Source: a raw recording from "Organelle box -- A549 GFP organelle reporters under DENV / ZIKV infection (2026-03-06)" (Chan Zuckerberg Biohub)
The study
Live A549 human lung adenocarcinoma cells, each well carrying one GFP-tagged organelle marker, were imaged in 3D every 6 h on a spinning-disk confocal, with Dengue virus, with Zika virus, or uninfected (two wells).

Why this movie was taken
It is one of 8 Zika fields (well D1) with the MAP4 marker, in a collection that also has 9 Dengue (C1) and 18 uninfected (A1, B1) fields for comparison. Nobody chose it for what it shows; it may be uneventful. Two grey panels show one field. Left: GFP-tagged MAP4, a microtubule marker, as a maximum projection that may not span the cells' whole depth (gamma 0.7, fixed contrast; brightest parts can saturate). Right: label-free phase, one plane, reconstructed from brightfield. 0.353 µm per pixel. Only 4 frames, at 0, 6, 12 and 18 h after the first; filming began a few hours after virus was added, exact delay and dose not given. No channel reports which cells are infected. Cells can move, divide or detach unseen between frames. Bleaching, drift and focus are uncorrected. Fields of one well may overlap and are not independent replicates.

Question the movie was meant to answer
Do the MAP4-labelled microtubules, and the shape, number or arrangement of the cells, change over 18 h in a well given Zika virus, and if so how?

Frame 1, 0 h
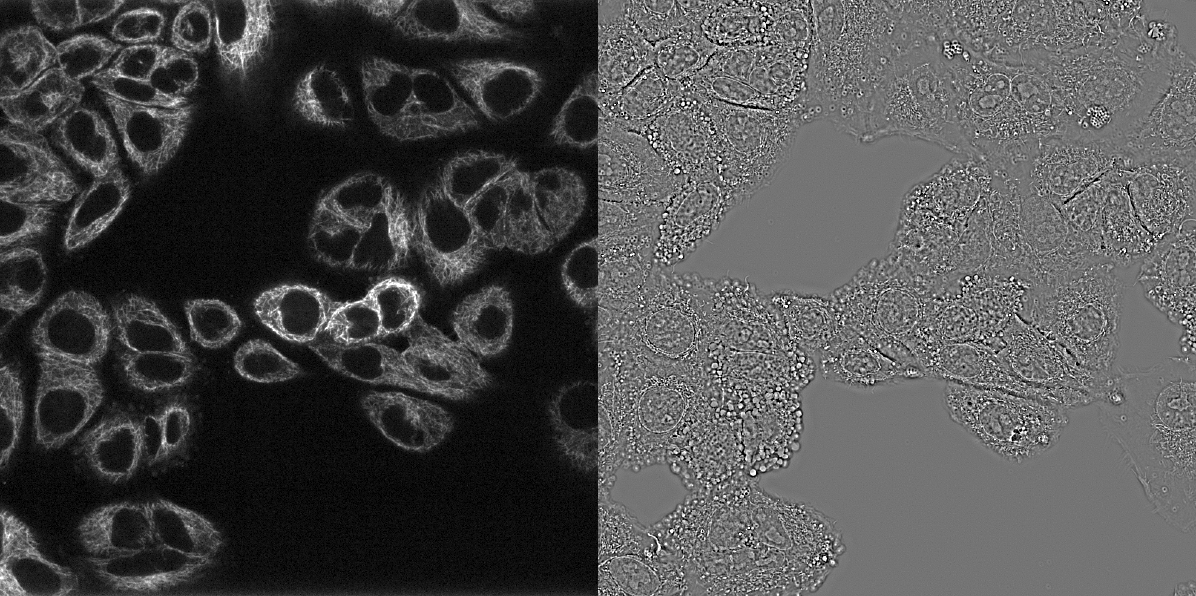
These A549 cells are flat, epithelial-like lung carcinoma cells that grow in adherent islands. Each builds a microtubule network that positions the nucleus and organelles, carries vesicle traffic and is rebuilt into a spindle at division. MAP4 binds along microtubules and stabilises them, so its GFP tag reports the polymer lattice. Zika virus replicates on remodelled ER membranes near the nucleus. In infected A549 and neural progenitor cells these sites can gather on one side of the nucleus, at the microtubule-organising centre, inside vimentin and microtubule cages [PMC13288479]. The experiment asks whether anything similar, or cell loss, develops here.

At this first time point, hours after virus was added, the cells look attached and in interphase. Fine MAP4 filaments curve around nuclei that exclude the marker and fan toward the cell edges; no spindle is evident. Phase shows cells spreading well beyond the MAP4 signal, probably because the projection misses their thin basal parts, so dark gaps between networks are not all empty substrate. Truly bare areas do remain between the islands, about a quarter of the field. A small cluster is much brighter, which could reflect varied expression or thicker cells. Several nuclei are indented, with filaments in the notch, and granules crowd some island margins. Both also occur in uninfected wells at the same time point, so neither says who is infected.

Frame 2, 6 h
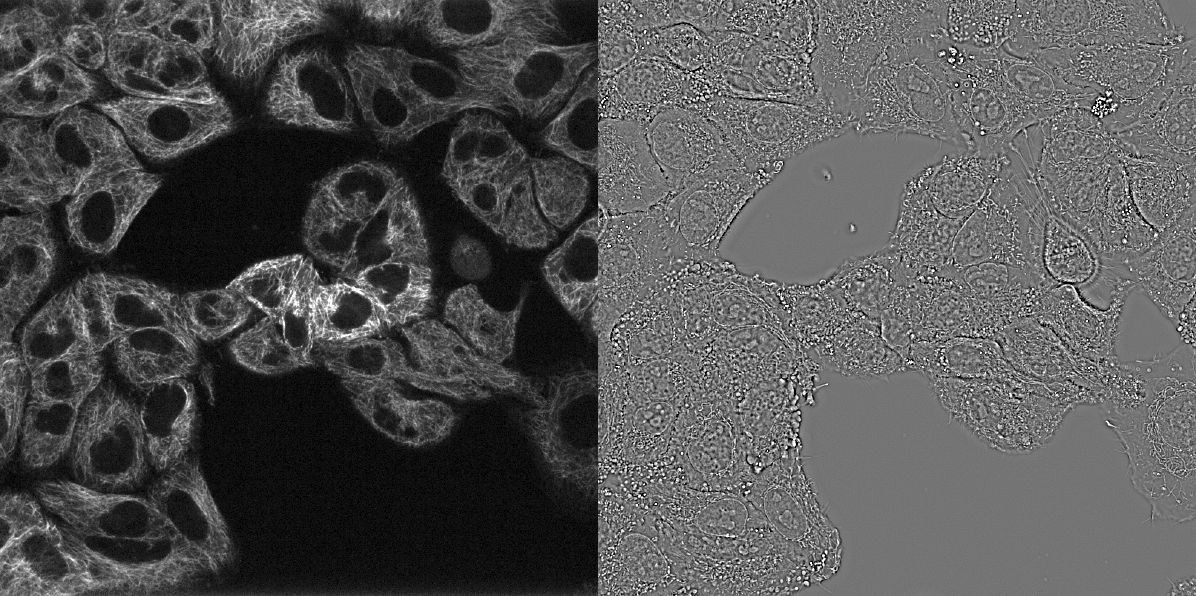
The islands stay attached and keep crawling and spreading, with no sign of widespread cell loss. In phase the upper bare area narrows from about 2,600 to 1,900 µm², a small hole in the lower-left island closes, and a lone cell on the right joins its neighbours. MAP4 networks look much broader, covering about 59% of the field instead of 41%, but cell-covered area grows only from 75 to 79%, and filaments now cross some nuclei. Much of the gain is therefore probably a projection passing through a different depth, plus real flattening, rather than new polymer. Uninfected wells broaden in the same way over this interval, so it is no sign of Zika. The same shift may explain why marginal granules look sparser.

The lattices remain fine and filamentous, without a consistent perinuclear cage. The bright cluster stays bright as its cells flatten, favouring higher expression over thickness.

One cell on the right has contracted to a pear shape, trailing thin retraction fibres, with MAP4 dim and diffuse instead of filamentous. It could be rounding for division, detaching or dying; no spindle shows, and part of it may lie outside the projection. An uninfected well contains a similar tear-shaped cell with diffuse MAP4 around what looks like a small spindle, so this shape needs no virus.

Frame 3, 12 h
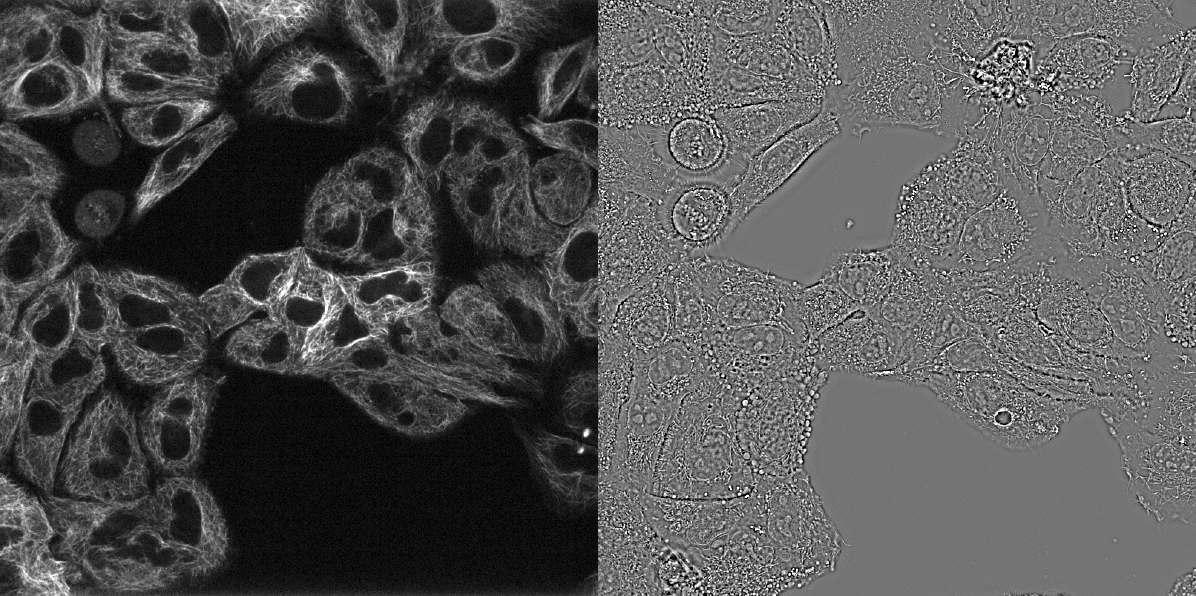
Cells in this field are dividing. At the right margin, two MAP4-bright bars about 6 µm apart lie between two flat neighbours, where one broad cell lay at 6 h. They are probably the two arms of a midbody, the microtubule bridge that daughters keep until they separate; uninfected wells show similar pairs. Beside the upper bare area two neighbouring cells have rounded, probably for mitosis. Each is a smooth sphere about 19 µm across with a crisp phase rim, its interphase lattice replaced by a dim haze. In other cells, mitotic phosphorylation loosens MAP4's grip on microtubules; the lower cell has a speckled centre that might be a spindle, but no poles are resolved.

The contracted cell from 6 h is gone, and flat, filamentous cells fill its place and the small gap beside it. It may have divided or respread, though unseen detachment is not excluded.

A coarse, granular clump has appeared on the upper island. Beneath it, the broad lattices of 6 h have given way to wisps and shapeless haze, so a cell there has probably died. A smaller clump lies at lower left. Otherwise the sheet remains attached. A few nuclei have MAP4 rings or a dense array on one side, which an ordinary centrosome could explain; most lattices stay fine, without a shared cage-like pattern.

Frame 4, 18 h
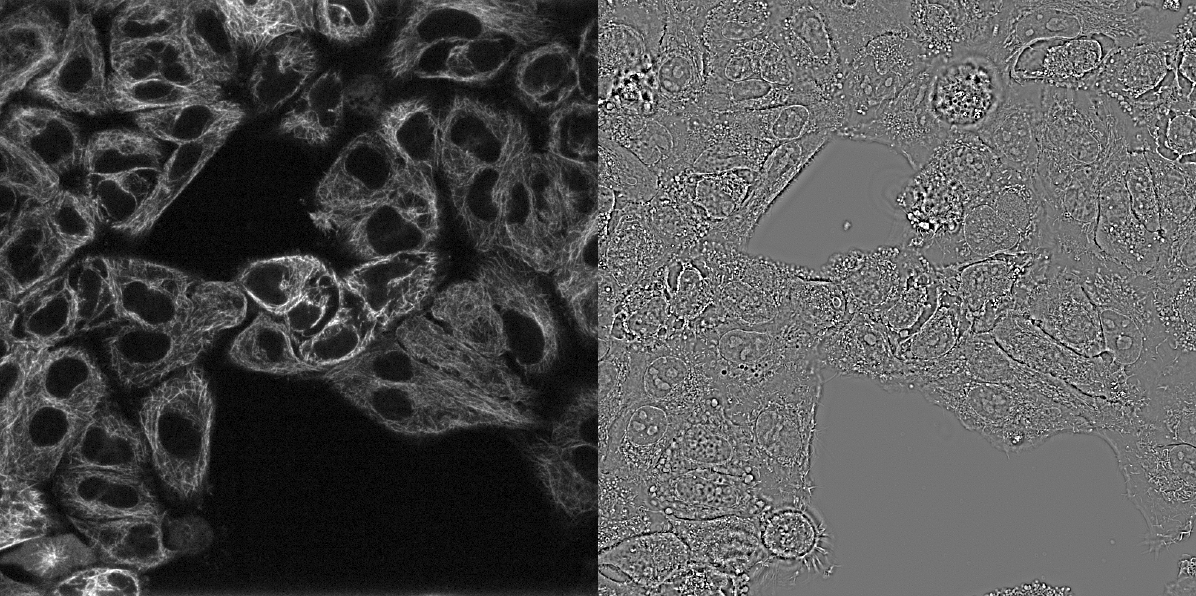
Several cells now hold sharply outlined spaces that exclude MAP4, the clearest new change. The bright cluster has compacted around a crescent gap and small holes. Similar crescents or dark-rimmed bodies appear in the island left of it, at the upper right and where the two spheres stood. They could be large vacuoles, cells enclosed by others, or retraction gaps. Two other fields of this Zika well show such bodies at 18 h; three uninfected fields show few or none. Zika makes ER-derived vacuoles in HeLa cells, fibroblasts and astrocytes [PMC7697661], but infection is unmarked here.

Division continues. Both spheres are gone, and flat cells with rebuilt lattices crowd their place, though no daughters can be tracked. On the upper island, the cell with one notched nucleus at 12 h is replaced by two facing cells, each with its own nucleus and a lattice swept to its outer side, probably daughters. At lower left one cell carries a MAP4 aster in a diffuse cytoplasm, probably an early or end-on spindle, and its neighbour has rounded with dim MAP4 and retraction fibres.

Coarsely granular bodies sit at three places, one spherical with faint, unstructured MAP4, probably a dying cell. Most lattices elsewhere remain intact, without a shared perinuclear cage.

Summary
A549 cells use microtubules to position nuclei and organelles, carry vesicles and, at division, build spindles. MAP4-GFP reports that polymer. At 0 h, attached interphase cells carried fine lattices curving around unlabelled nuclei, and some nuclei were already notched. By 6 h the islands had spread, a small hole had closed and MAP4 networks looked broader, probably in part because the projection sampled a different depth; uninfected wells did the same. One cell had contracted, with dim, diffuse MAP4; by 12 h flat cells filled its place. At 12 h a probable midbody joined two cells at the right margin, and two neighbours were spherical with dim MAP4, probably in mitosis. By 18 h flat cells occupied their site, one cell of the upper island had probably become two, and at lower left one cell carried an aster and its neighbour had rounded. A granular, probably dying cell replaced lattices on the upper island at 12 h, and granular bodies lay at three places by 18 h. At 18 h MAP4-free crescents and dark-rimmed bodies had appeared in several cells. Most of the sheet stayed attached and kept its lattices.

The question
Partly. Arrangement changed steadily: the upper bare area shrank from about 2,600 to 1,900, 1,700 and 1,200 µm², and the lower one narrowed but stayed open. Uninfected fields spread too. Individual cells rounded (6, 12 and 18 h), probably mostly for division, as also happens without virus. Most cells kept fine MAP4 lattices, with no shared perinuclear cage. The late change that differs from controls is structural: at 18 h strongly textured phase material (granular bodies, dark rims and rounded cells together) covered 9 to 12% of cell area in three Zika fields, including this one, and 3 to 4% in three uninfected fields, whereas at 12 h the two groups overlapped. This fits a Zika effect, but the three Zika fields share one well, density differs, and no label shows infection, so it is a correlation. Cell number cannot be judged reliably, because cells cross the field edge and divide or detach unseen. The remaining fields, more wells and infection staining are needed.

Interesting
1. At 18 h the lower-left cell shows one MAP4 aster in a diffusely labelled cytoplasm. It could be an early or end-on spindle, or a monopolar one from failed pole separation. An uninfected well shows a similar cell at 18 h, so it is probably ordinary mitosis. Imaging every few minutes with DNA and centrosome labels would decide.

2. Several MAP4 networks seem to enclose two nuclear voids without a clear boundary between them, already at 0 h and again at 18 h. This could mean failed cytokinesis, fusion, or tightly joined daughters. Uninfected fields contain many such pairs, so the virus need not be involved. Membrane and DNA staining would separate the options.

3. By 18 h the bright cluster and at least three other places had crescent gaps or dark-rimmed bodies, and two other fields of this well had them too. These could be large vacuoles, which Zika makes from ER in HeLa cells, fibroblasts and astrocytes [PMC7697661], or one cell engulfing another, or cells pulling apart. The appearance is clear, its cause is not. Full z-stacks with membrane, DNA, ER, lysosome and viral-envelope labels would separate these.

